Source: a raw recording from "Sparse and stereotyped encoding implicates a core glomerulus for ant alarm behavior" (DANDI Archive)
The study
The authors image odour-evoked calcium signals in the antennal lobe, the brain's first smell centre, of living clonal raider ants (Ooceraea biroi). They ask how alarm pheromones are represented across glomeruli and how alike this is between individuals.

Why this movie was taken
It is one recording of many, in which ants received alarm pheromones, general odorants or paraffin oil (negative control). Here a transgenic worker, 97-104 days into adulthood, received the alarm pheromone 4-methyl-3-heptanol (48%) from 2.3 to 7.3 s. Olfactory sensory neurons express GCaMP6s (ObirOrco-QF2, 15xQUAS-GCaMP6s; brighter when calcium rises); their axons end in the glomeruli. Right antennal lobe, two-photon; up is lateral and right anterior, though the picture may be rotated or mirrored. Left panel: fluorescence, dim planes brightened. Right panel: largest rise (dF/F) among planes over the first two volumes, black 0% or less, white +150%; falls are not shown. Each frame is a maximum projection of 8 of 33 planes, 15 µm apart (35-140 µm deep), so depth is lost. 40 frames, about 1.2 s apart, 0-47.18 s; pixel 0.385 µm. Sideways shifts were corrected, bleaching was not; tissue movement or depth drift can cause speckle, patches or bright edges at right.

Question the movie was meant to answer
Does fluorescence in the antennal lobe change around the odour pulse, and if so where, when and for how long?

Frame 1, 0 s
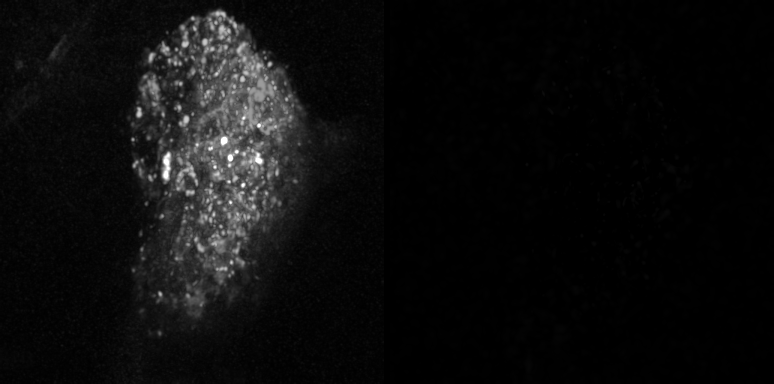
The right antennal lobe is at rest, about 2 s before the alarm pheromone arrives, and the labelled structures are the axons of olfactory sensory neurons entering from the antenna. In insects generally, each such neuron expresses mainly one odorant receptor together with the co-receptor Orco, and neurons sharing a receptor converge on the same glomerulus. Odorant binding opens the receptor-Orco channel, the neuron fires, and calcium enters its terminals as they release transmitter onto projection neurons and local interneurons. GCaMP6s here reports that presynaptic calcium, so the signal is the antenna's input to the brain, not the lobe's output.

Clonal raider ants have about 500 glomeruli, and the pulse of 4-methyl-3-heptanol will test whether few or many of them carry the alarm message.

The axons already show the lobe's outline through resting GCaMP6s fluorescence, with diffuse neuropil and many bright puncta. The puncta are probably axonal swellings or reporter accumulations; steady brightness alone does not mean activity. Glomerular borders are hard to separate because depths overlap in the projection. The dF/F map is almost black, showing no organised rise, but this volume is part of its own baseline, so near-zero change is expected.

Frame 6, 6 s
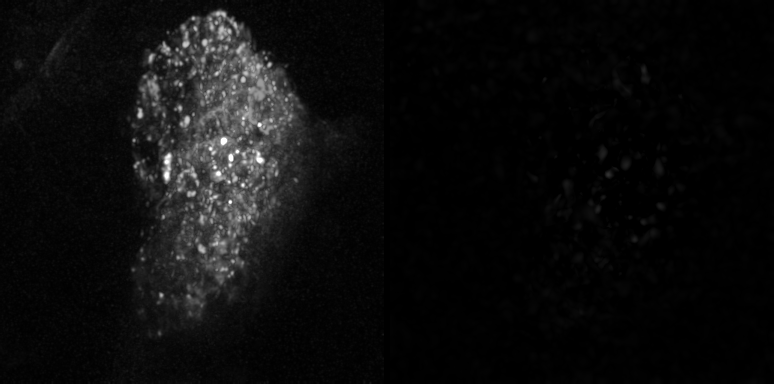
The antennal lobe has not yet shown a clear alarm-pheromone response, although the nominal pulse began about 3.7 s ago. A strong volley from the antenna should raise terminal calcium enough for GCaMP6s to report it within about a second, so either the odour is reaching the antenna late or the input so far is weak or confined to very few glomeruli.

The sensory axons keep nearly the same pattern of puncta and neuropil, with no glomerulus-sized patch brightening. By 6 s a few small, faint rises dot the central lobe, and one central punctum has become distinctly brighter. Most earlier faint spots shifted from volume to volume, which fits puncta moving slightly in depth better than sustained firing. The spots at 6 s could still be an early response or spontaneous calcium in single terminals. Persistence and spread into a compact glomerular shape would favour odour-driven input.

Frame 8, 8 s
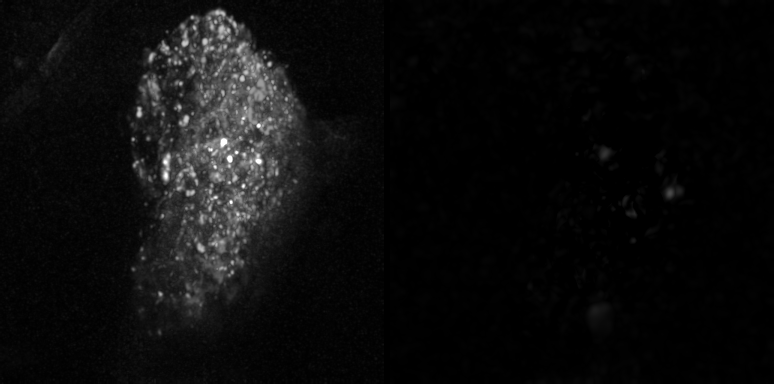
Calcium now seems to be rising in a few sensory terminal fields, the first sign of a sparse alarm-pheromone input, though still tentative. Two sites, one near the lobe's edge and a rounder, broader patch toward its presumably medial end, are faint at 7 s and stronger at 8 s. A third, central patch also stands out, while much of the speckle fades. Growth into compact patches fits many axons sharing a receptor firing together in one glomerulus better than scattered single terminals. Most of the lobe stays dark, so any input is selective and modest.

These rises straddle the nominal end of the pulse, so odour delivery to the antenna may lag the valve. Depth movement is the main alternative: the central punctum that was bright at 6 s has dimmed, which weakens it as an early response, and crescent-shaped edges appear beside the patches. The broad medial patch is less easily explained by shifting puncta; its persistence will be the test.

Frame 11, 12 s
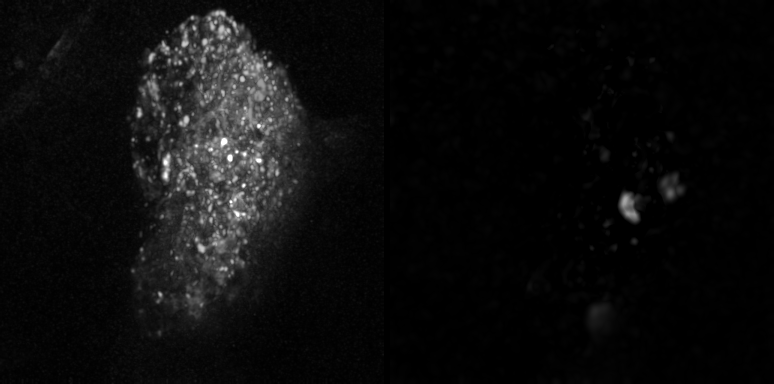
Calcium has now risen strongly in one compact sensory terminal field, the clearest sign yet that the alarm pheromone drives a few glomeruli. This bean-shaped field, about 8 µm across and between the lobe's centre and its anterior edge, jumps up between 8 and 10 s, then strengthens more slowly to about +100% at its brightest. The same axons brighten in the fluorescence itself. Its neighbour at the edge keeps its earlier rise and widens into a clustered patch, while the medial disc gains a little but stays faint. The earlier central patch weakens, and most of the lobe stays silent.

Sustained, compact rises fit groups of same-receptor axons firing together. The thin crescents I linked to movement at 8 s lie where the bean appeared, so they may have been its onset. Depth drift is now a weak alternative, because the speckle elsewhere is at its lowest since the pulse began just as the bean rises.

The strong rise follows the nominal pulse end by up to about 2.5 s. Delayed delivery is the likeliest reason: a sister study with a similar setup treated the first five volumes as pre-response baseline and volumes 9-14 as the peak (PMC11265976). An off-response remains possible.

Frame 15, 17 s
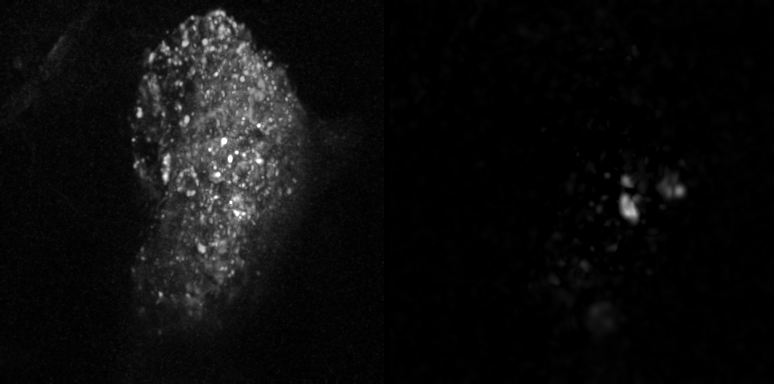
The strongest sensory terminal field stays high in calcium rather than recovering, now almost 10 s after the nominal pulse end. The bean-shaped field climbs for another 2-3 s to nearly +120% at its brightest, then holds a plateau through 17 s. The cluster at the lobe's edge also stays up, with one round spot in it becoming brighter, and the medial disc slips only slightly as small spots gather beside it.

GCaMP6s normally decays within a few seconds once calcium entry stops, so a true plateau needs continued supply. Receptor neurons may keep firing on lingering odour. Their terminals may also release calcium from internal stores: in fly olfactory axons a 5 s odour recruits such stores, and responses last about 40-90 s (PMC3226658).

A smaller field just lateral to the bean is harder to read. It is only about 4 µm wide and jumps from nothing to full strength in one volume at 13 s, which fits a punctum displaced in depth at least as well as a second glomerulus. Growing scattered speckle in the medial lobe by 17 s shows that some displacement is present. A gradual return to baseline would favour odour-driven input for the bean.

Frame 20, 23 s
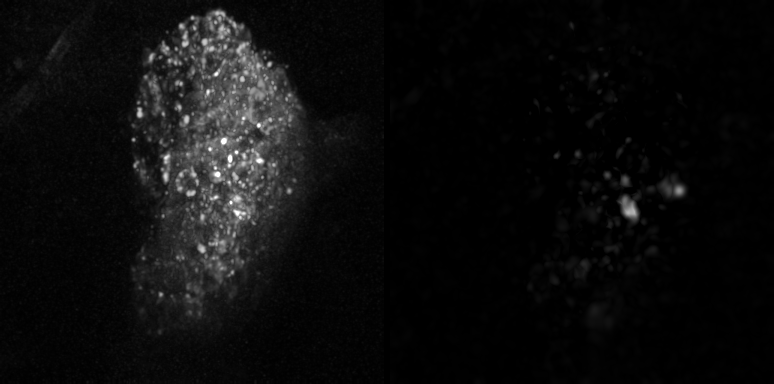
The strongest sensory terminal field is starting to lose calcium, but only slightly, about 16 s after the nominal pulse end. The bean-shaped field holds until 19 s, then dims and narrows by 21 s and changes little afterwards. The smaller field lateral to it also weakens. In the edge cluster the diffuse part fades while one round spot stays bright, so these may be separate terminal groups with different time courses. The medial disc declines smoothly, from about +9% on average at 17 s to about +7% at 23 s, and is still recognisable.

Falling calcium supply to the terminals would explain the partial decline, with uncorrected bleaching adding little, since the lobe as a whole dims by only about 1%. However, the bean's drop coincides with new speckle across the lobe, including its lateral half. These are small dots and streaks at single puncta, not glomerulus-sized fields, so they suggest a depth shift rather than recruited glomeruli. That shift weakens the bean's sudden step as evidence of recovery, whereas the disc's smooth decline is less affected.

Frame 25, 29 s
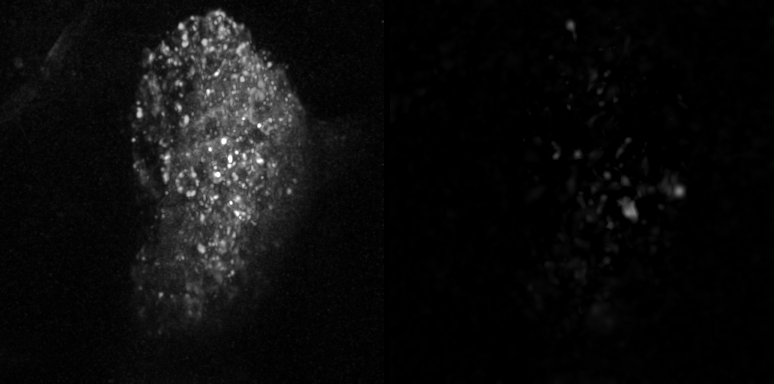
The strongest sensory terminal field is slowly losing calcium signal, though it remains well above baseline about 22 s after the nominal pulse end. The bean-shaped field fades gradually from about 24 s while staying in place, and its lateral part dims most; at 29 s it keeps roughly half of its peak rise. The medial disc, also near half of its peak, falls in parallel. The diffuse part of the edge cluster weakens too, but its round spot falls less. That difference argues against uniform bleaching as the whole cause.

A gradual fall is what I said at 17 s would favour odour-driven input: receptor neurons probably fire less as residual odour clears, while terminals pump calcium out. The fall is slow for GCaMP6s itself, so the slowness probably lies in the odour's clearance or in calcium still leaving internal stores.

A dot at the lateral tip and a small hook-shaped spot near the lobe's posterior edge have strengthened and persist. They are punctum-sized, which suggests continuing displacement in depth, not newly recruited glomeruli.

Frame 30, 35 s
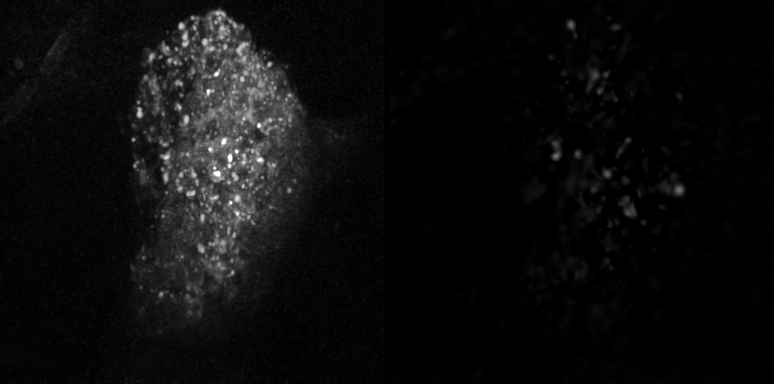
The strongest sensory terminal field keeps losing calcium signal, now about 28 s after the nominal pulse end. The bean-shaped field dims steadily from 30 s onward, and by 35 s it is no brighter than the spots around it. The medial disc has almost gone. This continued return toward baseline fits receptor neurons firing less as residual odour clears and terminals removing calcium. Bleaching contributes little, because the lobe's overall fluorescence barely changes in this interval.

Local displacement shows again at 35 s. The hook-shaped spot brightens and spreads, puncta strengthen in the lateral lobe, and a faint diffuse patch lies at the posterior edge from 33 s. That patch is broad enough to be a terminal field, but its lateness and the concurrent speckle make movement likelier than a new odour response.

The edge cluster's round spot loses only about a tenth to a sixth of its rise and sits on a resting punctum. It first brightened together with the cluster, and a second trial of this odour in the same ant lights the same spot with a similar slow time course. It therefore probably belongs to the odour-driven cluster, with slower clearance than its surroundings, although displacement may add to it.

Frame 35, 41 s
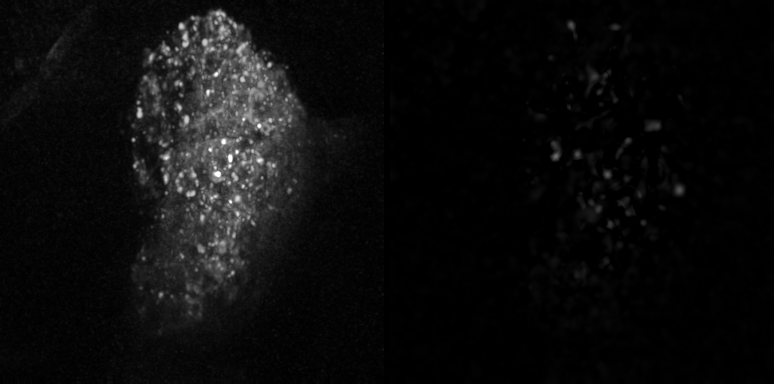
The strongest sensory terminal field has now nearly lost its calcium signal, about 34 s after the nominal pulse end. The bean-shaped field holds through 36 s, dims by 38-39 s, and by 41 s is only a few faint slivers, while the diffuse part of the edge cluster also almost vanishes. This fits receptor neurons falling quiet as residual odour clears and their terminals pumping calcium out. However, the break-up into slivers suggests that tissue movement also distorts the final decline and could hide part of what remains.

The cluster's round spot persists but is also slowly fading, as expected if its axons clear calcium later than their neighbours. The hook-shaped spot near the posterior edge and the lateral tip dot do not fade with the fields, consistent with displaced puncta rather than continued firing. The faint posterior patch is no longer distinct after about 36 s, so it shows no sustained late input.

At 41 s a compact, straight-edged patch appears abruptly near the anterior edge, lateral to the bean, as speckle strengthens across the lobe. It is probably another shift; only its persistence would make spontaneous firing in a new glomerulus worth considering.

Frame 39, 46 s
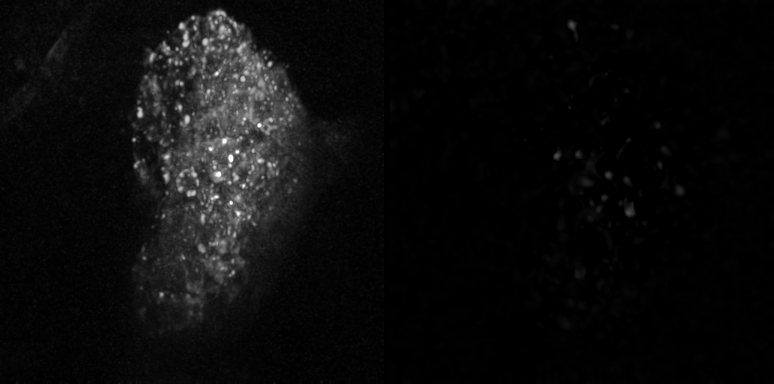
The sensory terminals are close to resting calcium about 39 s after the nominal pulse end, but a small remnant still shows at the strongest field. Only faint slivers mark the bean-shaped field through 45 s; at 46 s a compact wedge, about 3 µm wide, brightens within one volume in the bean's medial half.

The tissue moves at the same moment. The hook-shaped spot near the posterior edge strengthens up to 45 s, then shrinks, and about three quarters of the scattered puncta, including the edge cluster's round spot, dim within one volume. Unrelated axons would not all stop firing together, so this supports movement, probably the tissue settling partly back toward its starting depth.

The wedge emerging as the tissue settles suggests that displacement had been hiding part of the bean's remaining signal, although a punctum coming into focus could look the same. Even so, the field is far below its peak, so most of the response has genuinely ended.

The straight-edged anterior patch shrinks over about 4 s to a dot. That could be a brief spontaneous calcium transient, but movement remains equally plausible.

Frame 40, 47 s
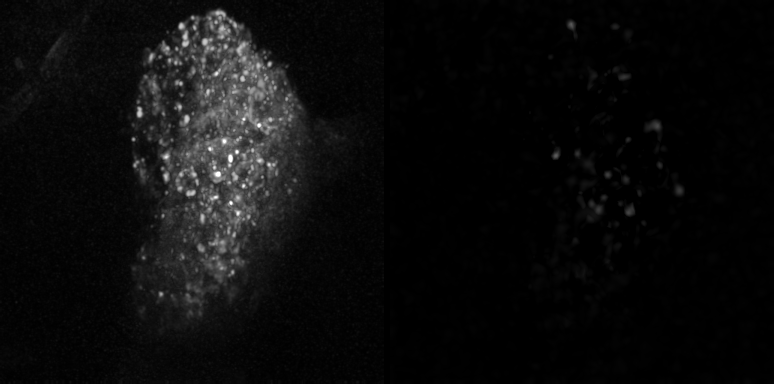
The sensory terminals stay near resting calcium about 40 s after the nominal pulse end, with the faint wedge still present at the bean's site. The strongest alarm-pheromone candidate therefore ends mostly, not completely, recovered.

The main change is at the anterior dot left by the straight-edged patch, which widens abruptly into a small hook within one volume. Repeated spontaneous calcium entry could do this, but thin streaks and another small straight-edged patch appear lateral to it in the same volume, so local tissue movement is likelier. Several puncta brighten slightly again, so the settling at 46 s was incomplete.

Taken together, the lobe's response is sparse: one compact field rising at about 8-10 s, holding to about 19 s, half gone by about 30 s and reduced to slivers by 41 s, with a weaker edge cluster and medial disc. Most of the lobe showed no sustained, glomerulus-sized rise. In a second trial of this odour in the same ant, fields matching all three rise within about a volume of the same times and fade slowly, whereas another alarm pheromone leaves all three sites nearly silent. Movement alone is therefore unlikely to have made them, though it distorts their details. A paraffin-oil trial is still needed as the direct control.

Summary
Olfactory sensory neurons carry odour information from the antenna to the antennal lobe, where axons sharing a receptor generally converge on one glomerulus. GCaMP6s here reports calcium in those axons, the lobe's input. The terminals showed no organised rise through about 6 s, although the nominal pulse ran from 2.3 to 7.3 s. Faint rises then formed in a cluster near the anterior edge and in a medial disc at 7-8 s. A compact, bean-shaped field, about 8 µm across and between the lobe's centre and anterior edge, rose strongly between 8 and 10 s, reached about +100% by 12 s, peaked near +120% and held until 19 s. It then declined gradually, was half gone by about 30 s and reduced to slivers by 41 s. The medial disc fell smoothly in parallel and had nearly gone by 35 s. Most late punctate signals probably reflect tissue movement. A small, faint wedge at the bean's site at 46-47 s shows that recovery is nearly complete, not total.

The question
Largely answered. Fluorescence rises locally around the pulse, with the clearest change after its nominal end. The bean-shaped field is dark at 0 s, strong at 12 s, smaller but bright at 23 s, slivers at 41 s and a faint wedge at 47 s. The edge cluster and medial disc are weaker but follow a similar course. No other glomerulus-sized field shows a sustained rise, so the visible input is sparse, although small or overlapping responses could be missed. Sparse alarm-pheromone responses among about 500 glomeruli were also found in younger workers of this species (PMC11265976).

A second trial of the same odour in this ant shows fields matching all three, starting within about a volume of the same times and fading slowly, despite stronger movement. A different alarm pheromone, 6-methyl-5-hepten-2-one, leaves these sites nearly silent and strongly lights another field. Spontaneous activity or movement alone is therefore unlikely. The late onset recurs in the repeat, which fits delayed delivery better than chance, but a fixed pulse length cannot exclude an off-response. No paraffin-oil trial was available, and movement distorts the later frames; bleaching is small, about a tenth over the whole movie.

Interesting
1. The bean-shaped field keeps its calcium high for about 12 s after the nominal pulse and needs about another 10 s to halve. Its receptor neurons may keep firing on lingering odour, or their terminals may release calcium from stores, as fly olfactory axons do after a 5 s odour, with responses of about 40-90 s (PMC3226658). Confidence that it outlasts the pulse is high, and in either cause low. Photoionisation measurements at the antenna, antennal recordings, varied pulse lengths and blocking of store release would test this.

2. The medial disc and edge cluster appear about one volume before the bean's strong rise but stay weaker. Their axons may carry receptors with different sensitivity or kinetics. Confidence is low, because planes are scanned in turn within each 1.2 s volume and movement could change the timing. A concentration series with fast single-plane imaging and a stable structural marker would test it.

3. Bright resting puncta are dense across the lobe, and more closely packed laterally than medially. They could be axonal swellings, or reporter accumulating in terminals of these roughly 100-day-old workers. Their presence is certain, their identity unknown. Comparing ages and a membrane reporter, with synaptic and lysosomal staining or electron microscopy, would distinguish these.

